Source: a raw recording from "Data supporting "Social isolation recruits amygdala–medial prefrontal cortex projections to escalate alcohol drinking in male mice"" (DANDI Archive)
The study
The authors image neurons of the basolateral amygdala (BLA) or medial prefrontal cortex in male mice, before or during social isolation, in a cued drinking task and a resident-intruder task. They ask how isolation and the BLA-prefrontal pathway affect alcohol drinking and neural responses to alcohol and social contact.

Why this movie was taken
It is one of many recordings, not chosen for what it shows. Mouse M2-1, before isolation, moves freely in its home cage with an unfamiliar juvenile, added roughly 30 s before the clip and present throughout. By protocol, the clip lies within a 5-min period of 20 Hz red light (590-650 nm) stimulating Chrimson-expressing BLA axon terminals; contact times are not stored. Prelimbic cortex is imaged by one-photon miniscope through a GRIN lens; GCaMP7f brightens when a neuron is active. Left: background-filtered fluorescence. Right: rise above each pixel's 25th percentile in this clip (a difference, not dF/F). 200 frames, 0-59.7 s, about 0.3 s apart, each averaging 3 raw frames. Contrast is fixed; no motion or bleaching correction was made for this clip; scale not recorded; the view may be rotated or mirrored.

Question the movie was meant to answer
How does prelimbic activity behave over time and across the field during a juvenile encounter with BLA-terminal stimulation?

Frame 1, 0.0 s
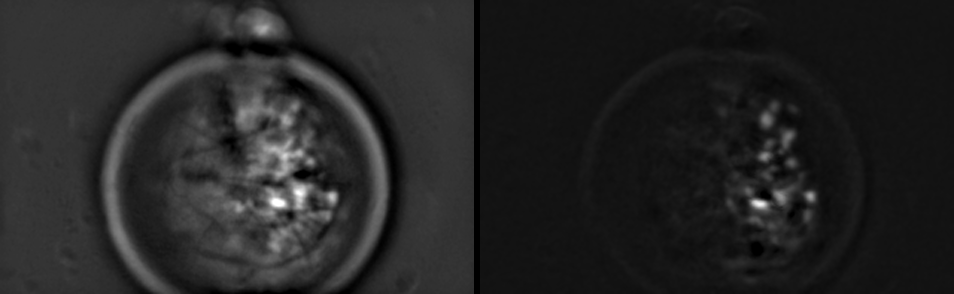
Prelimbic cortex holds excitatory pyramidal neurons and local inhibitory interneurons, and it receives glutamatergic axons from the BLA that carry information about emotional value. In slices, these axons excite pyramidal cells directly and also evoke feed-forward inhibition (PMC9803354, PMC4804386), so driving them can raise or suppress a given cell's firing. Here red light should be making the Chrimson-bearing terminals release glutamate 20 times a second while the mouse also takes in the sight, smell and touch of an unfamiliar juvenile. Spiking lets calcium into each neuron and GCaMP7f brightens, fading over a few tenths of a second or more, so individual light pulses will not be resolved.

The clip opens with a subset of neurons already active: a dozen or so soma-sized spots stand above their own low level, one much more strongly than the rest, all on one side of the lens. The other side, crossed by dark blood vessels, shows almost no rise, perhaps because fewer cells there express the sensor or lie in focus. A few dark patches among the active cells are below their reference level, because those cells are quiet now or, where they abut a bright cell, because background filtering leaves a dim halo around it. With stimulation and juvenile already present, this frame cannot separate their effects from ongoing activity.

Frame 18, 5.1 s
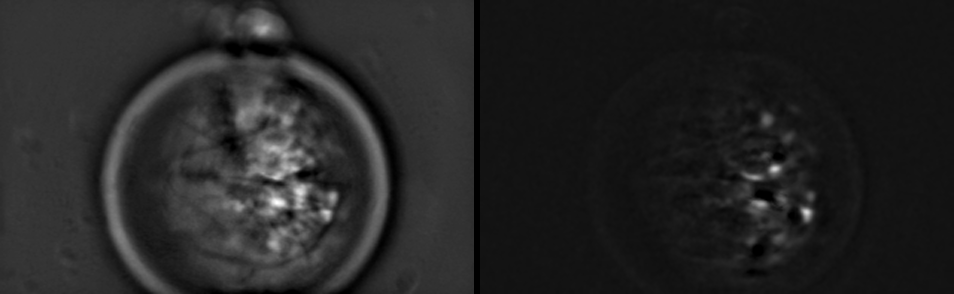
Activity is passing from some prelimbic neurons to others rather than rising or falling together. The neuron beside the strongest cell flares by 0.9 s, then fades. The strongest cell also weakens, and several cells in the upper group dim over about 5 s. The indicator's own half-decay is about 0.3 s in fly neurons (PMC10060165), so these cells either kept firing at a falling rate or clear their calcium slowly. Meanwhile a cell between the two groups strengthens by 4.2 s, and another near the lens edge becomes one of the strongest by 5.1 s.

If the light train is steady, as the protocol specifies, these opposite changes argue against BLA input simply setting one common level. Local inhibition, adaptation and changing contact with the juvenile could each contribute; the movie cannot choose between them.

A thin arc brightens from about 3.6 s and is still growing at 5.1 s. The blood vessels move by less than a twentieth of a cell width, far too little to create it, so it is probably a calcium signal, in a process or in a cell partly shadowed by the vessel beside it. The strongest cell's loss is likewise too large to be movement.

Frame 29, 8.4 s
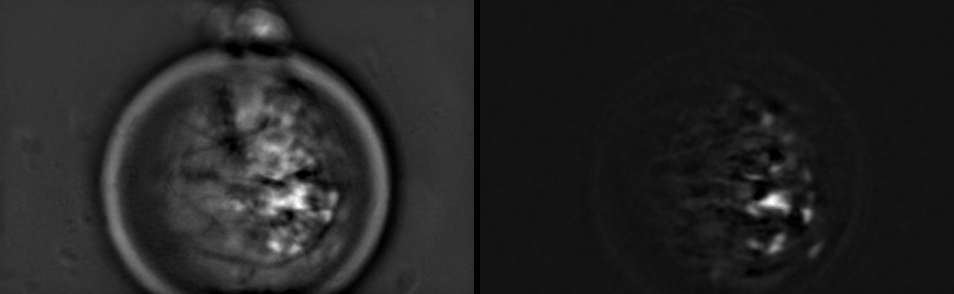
Prelimbic activity keeps moving between cells, now toward the middle and lower groups. At about 7.2 s, neurons beside the central dark patch begin to brighten, and by 8.4 s they give the strongest signal in the field, while an adjacent cell that had strengthened by 6.6 s dims slightly. GCaMP7f rises faster than this climb of more than a second, so spikes probably accumulated in a sustained burst; the broad, uneven patch may be two or more overlapping cells. A lower-group neuron strengthens more gradually from 5.7 s, and another near the lens edge appears by 7.2 s. Meanwhile, the cell between the groups fades and the earlier edge cell weakens.

This selective recruitment under a nominally steady train suggests that local circuitry or social input shapes who fires, but contact times are missing. The faint vessel-like streaks mark a real tissue shift, but one of less than a twentieth of a cell width. It cannot explain the flare, or the arc, which fades over seconds as the active cells do.

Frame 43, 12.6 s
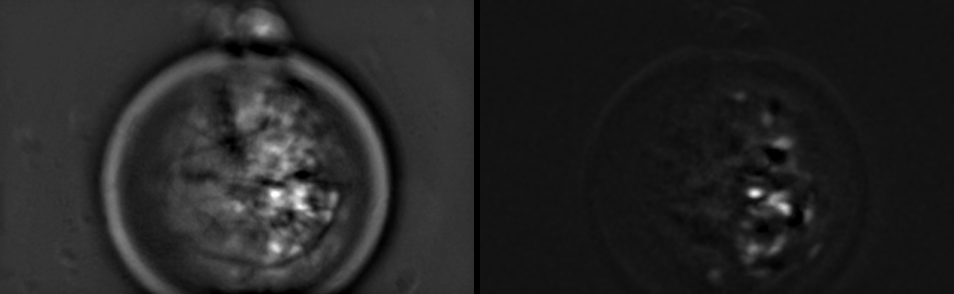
The middle group's burst winds down while its neighbours take over, so activity is still changing hands between nearby prelimbic cells. The burst holds near its peak until about 9.9 s, then fades over nearly 3 s, slower than GCaMP7f would clear after an abrupt stop. Firing may have tapered through adaptation or inhibition, although slow calcium clearance would look similar. Its two lobes change relative strength, with the lobe toward the lens edge outlasting the other at 10.5 s, which supports at least two cells.

A compact neuron at the margin of the central dark patch switches on by 9.9 s, strengthens by 10.5 s and is the strongest by 12.6 s. Weaker signal spreads through the lower group from about 11.1 s, and an upper neuron brightens by 12.6 s, while two cells near the lens edge fade. The vessel-like streaks fade as the tissue moves back by a small fraction of a cell width, too little to fill the dark patch. That patch probably fills because the compact cell beside it has switched on and the opening cell's filter halo has waned.

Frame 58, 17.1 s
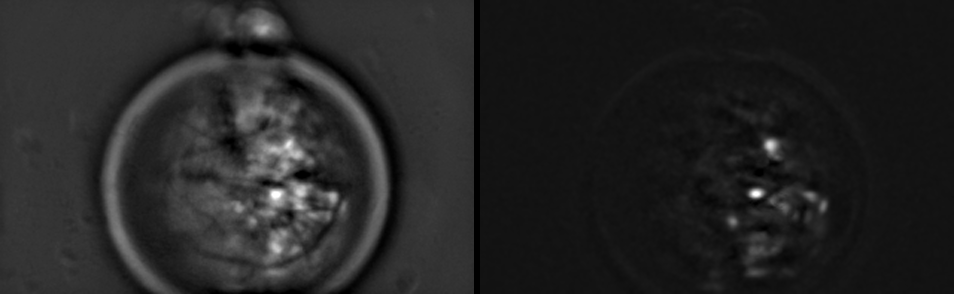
One prelimbic neuron now holds a sustained high state while activity keeps changing around it. The compact cell beside the central dark patch strengthens until about 15-16 s and stays the strongest through 17.1 s. GCaMP7f would clear faster than this, so it is probably still spiking, perhaps through persistent BLA or recurrent excitation. As the same nominal train was running before it switched on, stimulation alone does not explain its timing.

Meanwhile, the middle group's burst keeps tapering and the lower group weakens. A small neuron toward the vessel-rich side appears by 14.1 s, peaks around 15.6-16.2 s, then dims. In the upper group, a neuron climbs from about 15.3 s, slightly offset from the fading earlier spot, so it is probably a different cell. Lens-edge cells also strengthen by 17.1 s.

The nearby dark patches fill, the upper one from about 15.3 s and the edge one after 16.2 s, each climbing steadily. The vessels barely move meanwhile, so these sites are probably cells that had been quiet and are now starting to fire.

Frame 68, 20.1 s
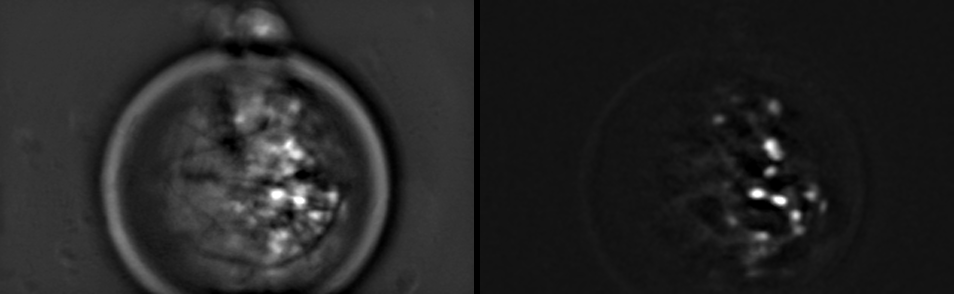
Prelimbic activity now accumulates instead of passing from cell to cell: new neurons join while the compact cell and the upper neuron stay high. Beside the compact cell, a neuron emerges from diffuse signal by 18.0 s and nearly matches it by 20.1 s. A cell nearer the lens edge follows by 18.6 s, another appears between the compact and upper cells by 19.2 s, and weaker ones join at the top of the field by 20.1 s. The upper neuron's lower lobe also strengthens, so it is probably a second cell.

These staggered, sustained rises suggest growing shared drive, perhaps from social input or recurrent excitation on top of BLA input; contact times are missing. Recruitment remains selective, since one lens-edge cell peaks near 18 s and then weakens, and the vessel-rich side stays mostly quiet.

Dark gaps deepen beside the brightening cells, so background filtering may contribute, and I would not read these or the earlier dark patches as inhibition.

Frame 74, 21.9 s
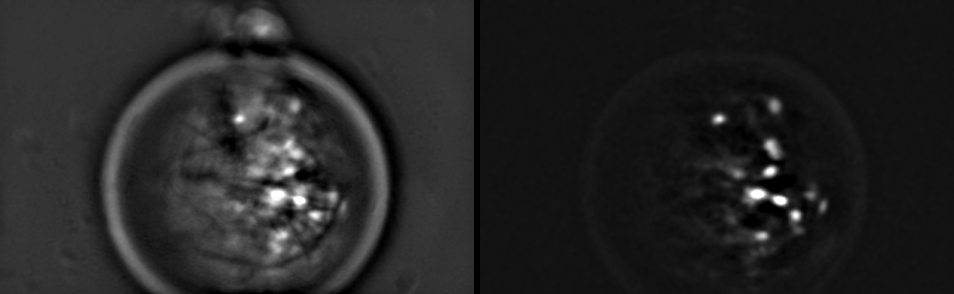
Prelimbic recruitment continues, but the active group is changing membership again rather than simply growing. The neuron between the compact and upper cells climbs steadily to become one of the strongest, and the weak cell at the top of the field nearest the vessel-rich side more than doubles between 20.1 and 21.9 s. A lower-group neuron and one of the lens-edge cells also strengthen. Over the same interval the upper pair dims, especially its upper lobe, and smaller cells in the lower group and near the lens edge fade. So the shared drive I suggested earlier cannot be uniform; adaptation or local inhibition may offset it in some cells.

The compact cell and its partner stay near the display ceiling, so further increases could be hidden. A shoulder grows on the compact cell's vessel-rich side from about 21.3 s, probably a neighbouring neuron. Nearby, a faint spot and diffuse haze emerge from 21.0 s, perhaps neuropil or out-of-focus cells becoming active; the vessels show no focus change large enough to produce them.

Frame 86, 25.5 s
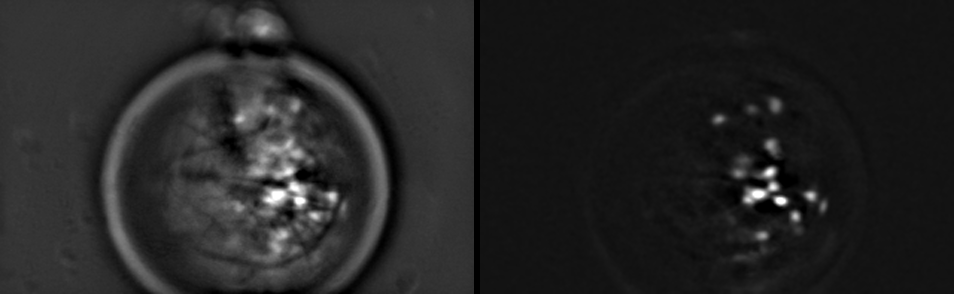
Prelimbic activity is concentrating in the central cluster while its outer members wind down. The shoulder on the compact cell's vessel-rich side resolves into a distinct lobe by about 23.1-23.7 s, supporting a separate neuron. Another neuron switches on in the gap between the compact pair and the cell above them: it is faint at 23.7 s, strong by 24.9 s and still strong at 25.5 s. That climb suggests accumulating spikes rather than one brief event. A lens-edge cell that had been fading also fires again, rising sharply from 22.8 to 23.7 s and then easing.

Meanwhile the top cell nearest the vessel-rich side, the upper pair and the lower-group neuron fade over seconds, consistent with tapering firing or slow calcium clearance. Neighbours joining a persistently active core could reflect shared BLA input or recurrent excitation, with inhibition or adaptation limiting others; the movie cannot separate these.

The earlier haze forms two soft spots that dim together after about 24.3 s, making out-of-focus cells more likely than neuropil.

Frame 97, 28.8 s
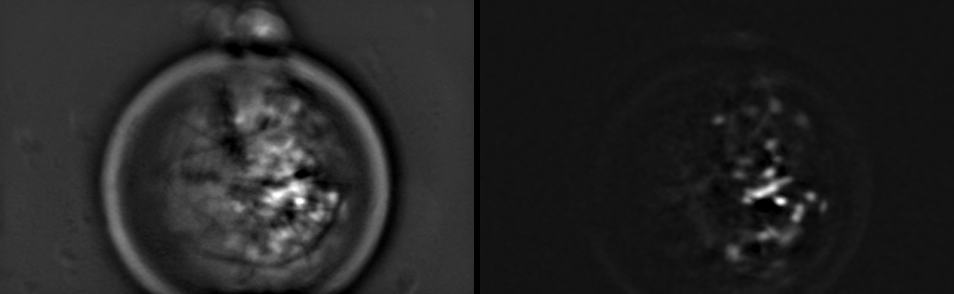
Prelimbic activity holds its pattern until about 27 s while most active cells slowly lose signal; then a second, differently shaped pattern builds. By 27.6 s the compact cell and the newer gap neuron begin to merge, and by 28.2-28.8 s they form a narrow bar that lengthens toward the lens edge, its outer end brightening about half a second after its middle. A branched streak grows across the lower group over the same second, with fainter lines among the upper cells.

These shapes are too long for single somata. They could be dendrites filling with calcium, as pyramidal neurons can do under strong excitation, overlapping neighbours becoming active together, or diffuse signal cut into strips by the fine dark vessels here. A shift in position or depth is unlikely: the vessels on the quiet side neither move by more than a small fraction of a cell width nor blur measurably as the bar forms, and the compact cell's partner stays in place. The lag along the bar is far too slow for a spike travelling down a dendrite, so calcium building up, or separate sources starting in turn, fits better.

A rounded spot on the lower group's vessel-rich side, emerging by 27.6 s and strong by 28.8 s, looks like a newly active neuron.

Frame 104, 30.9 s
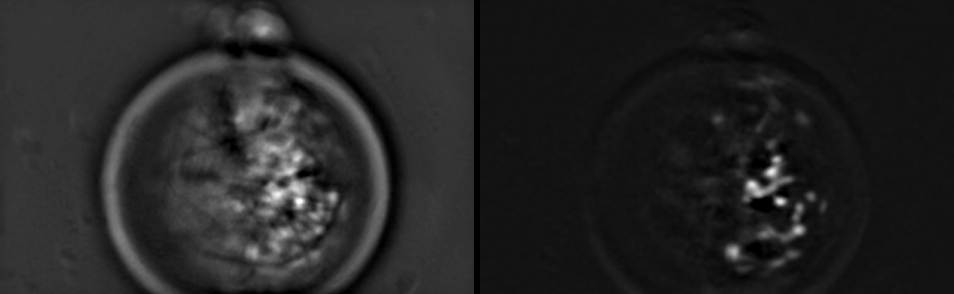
Round, soma-sized signals now strengthen at several sites while the elongated streaks largely persist, so prelimbic neurons are probably being recruited again alongside whatever sources make the streaks. A neuron at the vessel-rich end of the bar is faint at 29.4 s, distinct by 30.0 s and among the strongest by 30.6 s. Above the bar, a small cell brightens from about 29.1 s and stays bright, joined by the cell below it. In the lower group, the rounded spot keeps climbing until about 30.6 s, which strengthens its reading as a neuron, and another spot appears at the streak's lens-edge end by 30.0 s and is strong by 30.9 s.

Two weak cells on the cluster's vessel-rich side fade meanwhile, and the lens-edge pair dims slightly, so drive remains selective. Local excitation or social input could favour the new cells.

The bar does not behave as one object: its middle loses over a third of its signal between 28.8 and 30.6 s while its outer end holds. Such unequal fading points to more than one calcium source, such as adjoining cells or processes, and argues against a maintained depth shift. The tissue moves by only a few hundredths of a cell width, too little to account for the latest brightening.

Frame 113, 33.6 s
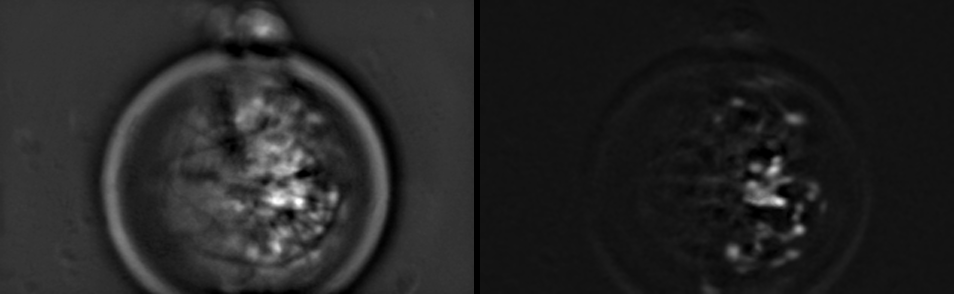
Prelimbic activity shifts again: neurons recruited around 30 s lose signal while others take over. The neuron at the vessel-rich end of the bar and the rounded lower-group neuron both dim over about 2 s, consistent with tapering firing. The round neuron just below the bar instead stays strong, and from 32.7 s signal spreads from it along the formerly dark gap toward the vessel-rich side. A neighbouring cell is probably joining it, since one soma would not lengthen this way, and the new signal lies where the clip's opening strongest cell stood.

Farther out, an upper neuron toward the lens edge brightens from about 32.4 s, a cell beside the column above the bar emerges from 33.0 s, and another appears near the top by 33.6 s. These scattered, soma-sized rises fit renewed recruitment by local or social input under the nominally steady train.

Vessel-like streaks strengthen alongside them, so the tissue does shift slightly, but by only a few hundredths of a cell width, too little to fill the gap. The bar's outer part persists for over 5 s, which no single brief dendritic event would do.

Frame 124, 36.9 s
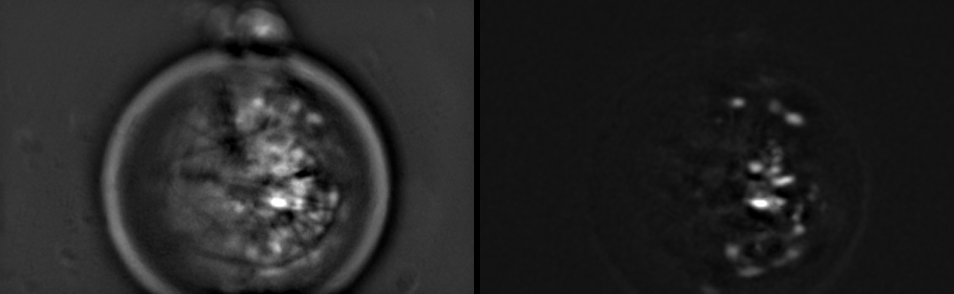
Prelimbic activity becomes concentrated in fewer, sharper sources, and dominance passes between neighbouring cells again. In the strip of signal that had spread from the round neuron, that neuron dims while the cell on its vessel-rich side keeps climbing and is the strongest in the field by 36.3-36.9 s. It occupies the same place as the cell that dominated at 0.0 s, so the same neuron has probably fallen quiet and fired again under one nominally steady train. Its rise, spread over more than 3 s since the strip first appeared, suggests accumulating spikes, perhaps from local excitation.

Just above, where the bar's outer end lay, an elongated signal strengthens mostly between 33.9 and 34.8 s, peaks near 35.1-35.4 s, then eases; it may be two close cells or a cell with its proximal dendrite. A round cell on the vessel-rich side rises and eases similarly, while the adjoining column loses its early strength. Two separate upper neurons also brighten by about 34.8 s and stay active.

The vessel-like and lower-group streaks fade meanwhile. A slight return of focus after about 35 s may sharpen these cells, but cannot explain their size or differing time courses.

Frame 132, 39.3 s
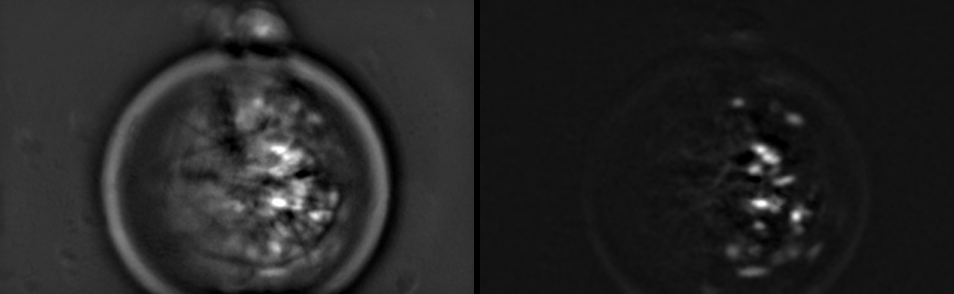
Prelimbic activity spreads out again, with new neurons joining while the strongest cell stays active. In the column above the central cluster, an elongated signal appears between 37.2 and 37.8 s, brightest at its lens-edge end, and resolves into two lobes. The lobe toward the vessel-rich side catches up and is slightly stronger by 39.0 s, so two adjacent neurons recruited in close succession are more likely than one long cell. A neuron near the lens edge climbs from about 37 s to become one of the strongest, and a smaller one below the cluster strengthens more slowly. The neuron just below the new pair, which had been fading, begins to climb from about 38.4 s.

These staggered climbs of a second or more suggest accumulating spikes, perhaps from local excitation or social input on top of the nominally steady BLA drive. Recruitment stays selective: the upper neuron toward the lens edge fades gradually, and the strongest cell eases slightly by 39.3 s.

A dark patch deepens beside the new pair by 39.0 s. Background filtering probably contributes, because it leaves a dim halo around bright cells, so I would not read the patch as inhibition.

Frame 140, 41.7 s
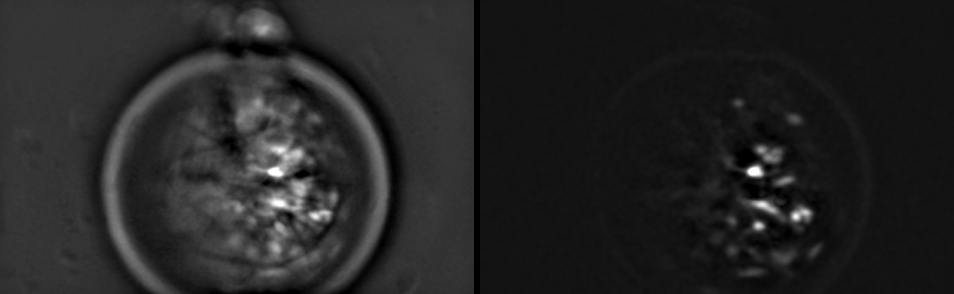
Prelimbic dominance passes to a neighbour again: the neuron just below the recently recruited pair keeps climbing and is the strongest in the field by 41.4-41.7 s, while both members of the pair fade. A rise this long suggests accumulating spikes. The pair's fading needs no competition from its neighbour, since it runs at about the pace at which well-separated cells have faded in this clip, losing half their signal in 3-4 s. Inhibition or adaptation remains possible, but the exchange alone does not show it.

The lens-edge neuron peaks near 40.2-40.5 s and then eases as the cell beside it strengthens, and the small neuron below the cluster keeps rising.

Between 40.8 and 41.4 s, a thin oblique streak emerges from the previously strongest cell and lengthens toward the lens edge by 41.7 s, while the lobed signal beside it dims. This resembles the bar seen around 28 s. The vessels move by only a few hundredths of a cell width meanwhile, so a shift in position or depth is unlikely; calcium in a process, or in a row of adjoining cells between fine vessels, fits better.

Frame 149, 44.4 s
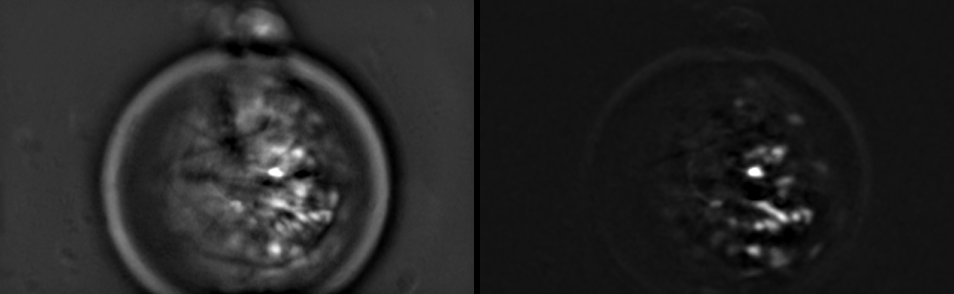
Prelimbic activity keeps its dominant neuron while weaker neighbours change places around it. That neuron stays near the display ceiling from 41.7 to 44.4 s, so it is probably still spiking, although changes above the ceiling would be hidden. In the upper column, a third neuron switches on beside the pair, on its lens-edge side and about a cell width away. It rises from about 41.7 s, peaks near 42.9-43.2 s and then eases, while both members of the pair continue to lose signal, so the pair has not recovered; the active spot has moved to a different cell.

The small neuron below the cluster peaks near 42.9-43.5 s and then dims as a softer neighbour on its lens-edge side emerges. A lower-group neuron also climbs, most steeply after 43.5 s, while the lens-edge cells ease. These local exchanges fit selective recruitment.

The oblique streak persists, but its outer part gains signal from 41.4 to 44.4 s while its inner end, at the previously strongest cell, fades. That takes seconds, far too slow for a propagating dendritic spike, and fits two sources on different time courses. The vessels barely move, so tissue shift does not explain it; the dark band below is probably exaggerated by background filtering around these bright sources.

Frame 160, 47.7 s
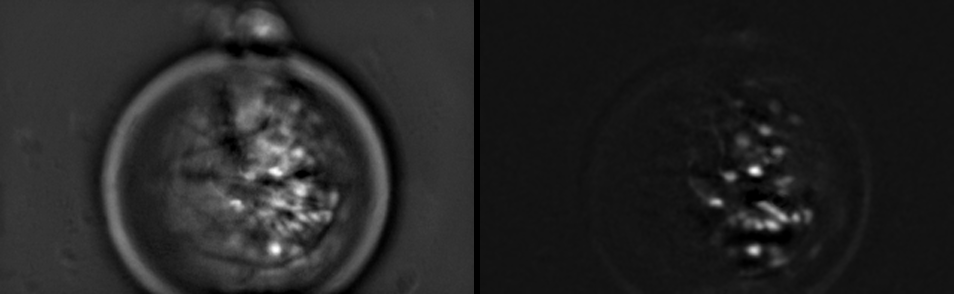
Prelimbic recruitment reaches toward the quieter, vessel-rich side, and one neuron there appears to light up together with one of its processes. Its soma is weak at 44.4 s, strong by 45.6 s and then stays bright, while a thin curved line joined to it appears by 45.0 s, peaks with the soma near 45.9 s and persists. Because the two rise together, and the vessels move far too little to draw such a line, a calcium-filled neurite is likelier than a vessel edge; spikes invading a dendrite could do this, though an axon remains possible.

By 47.7 s a second neuron, faint at 47.1 s, switches on beside the dominant cell with a similar thin line above it. Upper neurons join one after another, at about 45.6, 46.2 and 47.7 s, while the pair's vessel-rich member fades and the dominant cell eases. These staggered onsets again favour local or social input over a uniform response to the nominally steady train.

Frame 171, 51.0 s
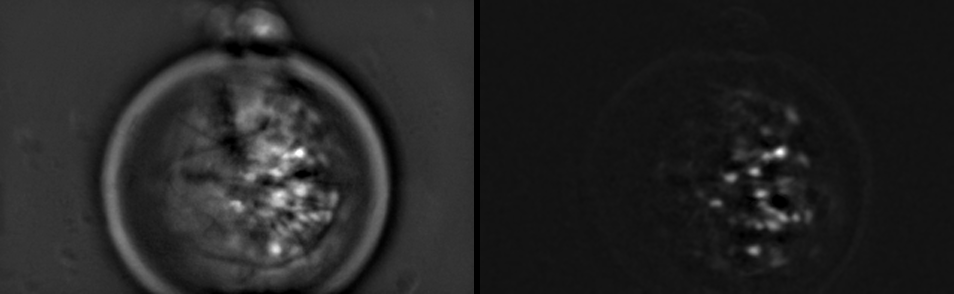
Prelimbic dominance moves from the long-dominant neuron to an upper neuron toward the lens edge. That cell was already moderately active, changes little until 49.2 s, then climbs to become the strongest by 51.0 s, while a small neighbour on its vessel-rich side joins from about 49.2 s. This is its second burst, after the one near 43 s. Just above the oblique streak, another neuron appears by 49.2 s, is strong by 50.4 s and holds. The former dominant cell and much of the lower row dim over about 2-3 s, through tapering firing or slow calcium clearance.

The vessel-rich-side soma and its curved line fade together, which supports a shared calcium signal. The line above the partner neuron instead vanishes by about 49.2 s while that soma stays strong, so I now doubt it was that cell's process.

A rounded, soma-sized dark spot completes beside the new cell from about 49 s. It lies exactly where the compact cell's former partner was bright, and that site has been losing signal since the mid-30s. It is therefore probably that neuron fallen quiet. Because the site was active for most of the clip, its reference level is high, and the darkness need not mean suppression below rest.

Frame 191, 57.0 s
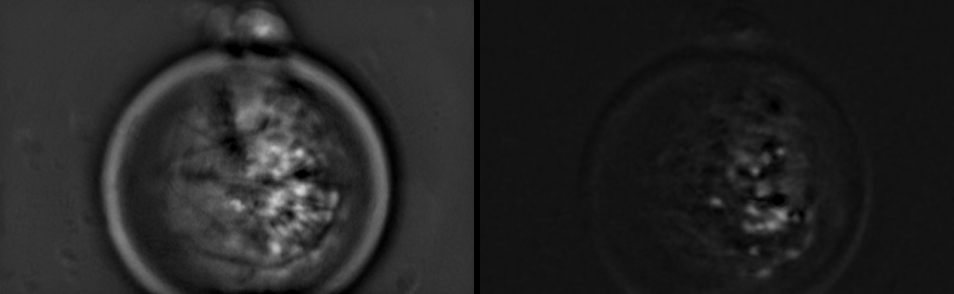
Prelimbic activity ebbs across most of the active group until about 55 s and then levels off. The upper neuron that had just become strongest fades steadily after 51.9 s, and the cells beside it, the neuron above the oblique streak and the lowest neuron weaken. A decline of similar size followed the build-up around 24 s; the difference now is that few strong new bursts replace the cells that fade. Each cell falls at about the pace seen all through the clip, so a shared withdrawal of drive is not needed; fewer fresh onsets would suffice, perhaps from a change in social contact or adaptation to the stimulation.

The decline is not universal. A lower neuron near the lens edge appears by 51.9 s and lasts beyond 54 s, and the lower row strengthens modestly by 56-57 s, so local recruitment continues.

The round dark spot keeps its place and shape, supporting a neuron that has gone quiet. New dark patches appear by 57.0 s, where earlier bright cells have faded. The rim changes too, but the tissue moves by less than a twentieth of a cell width, too little to account for the lower row's strengthening.

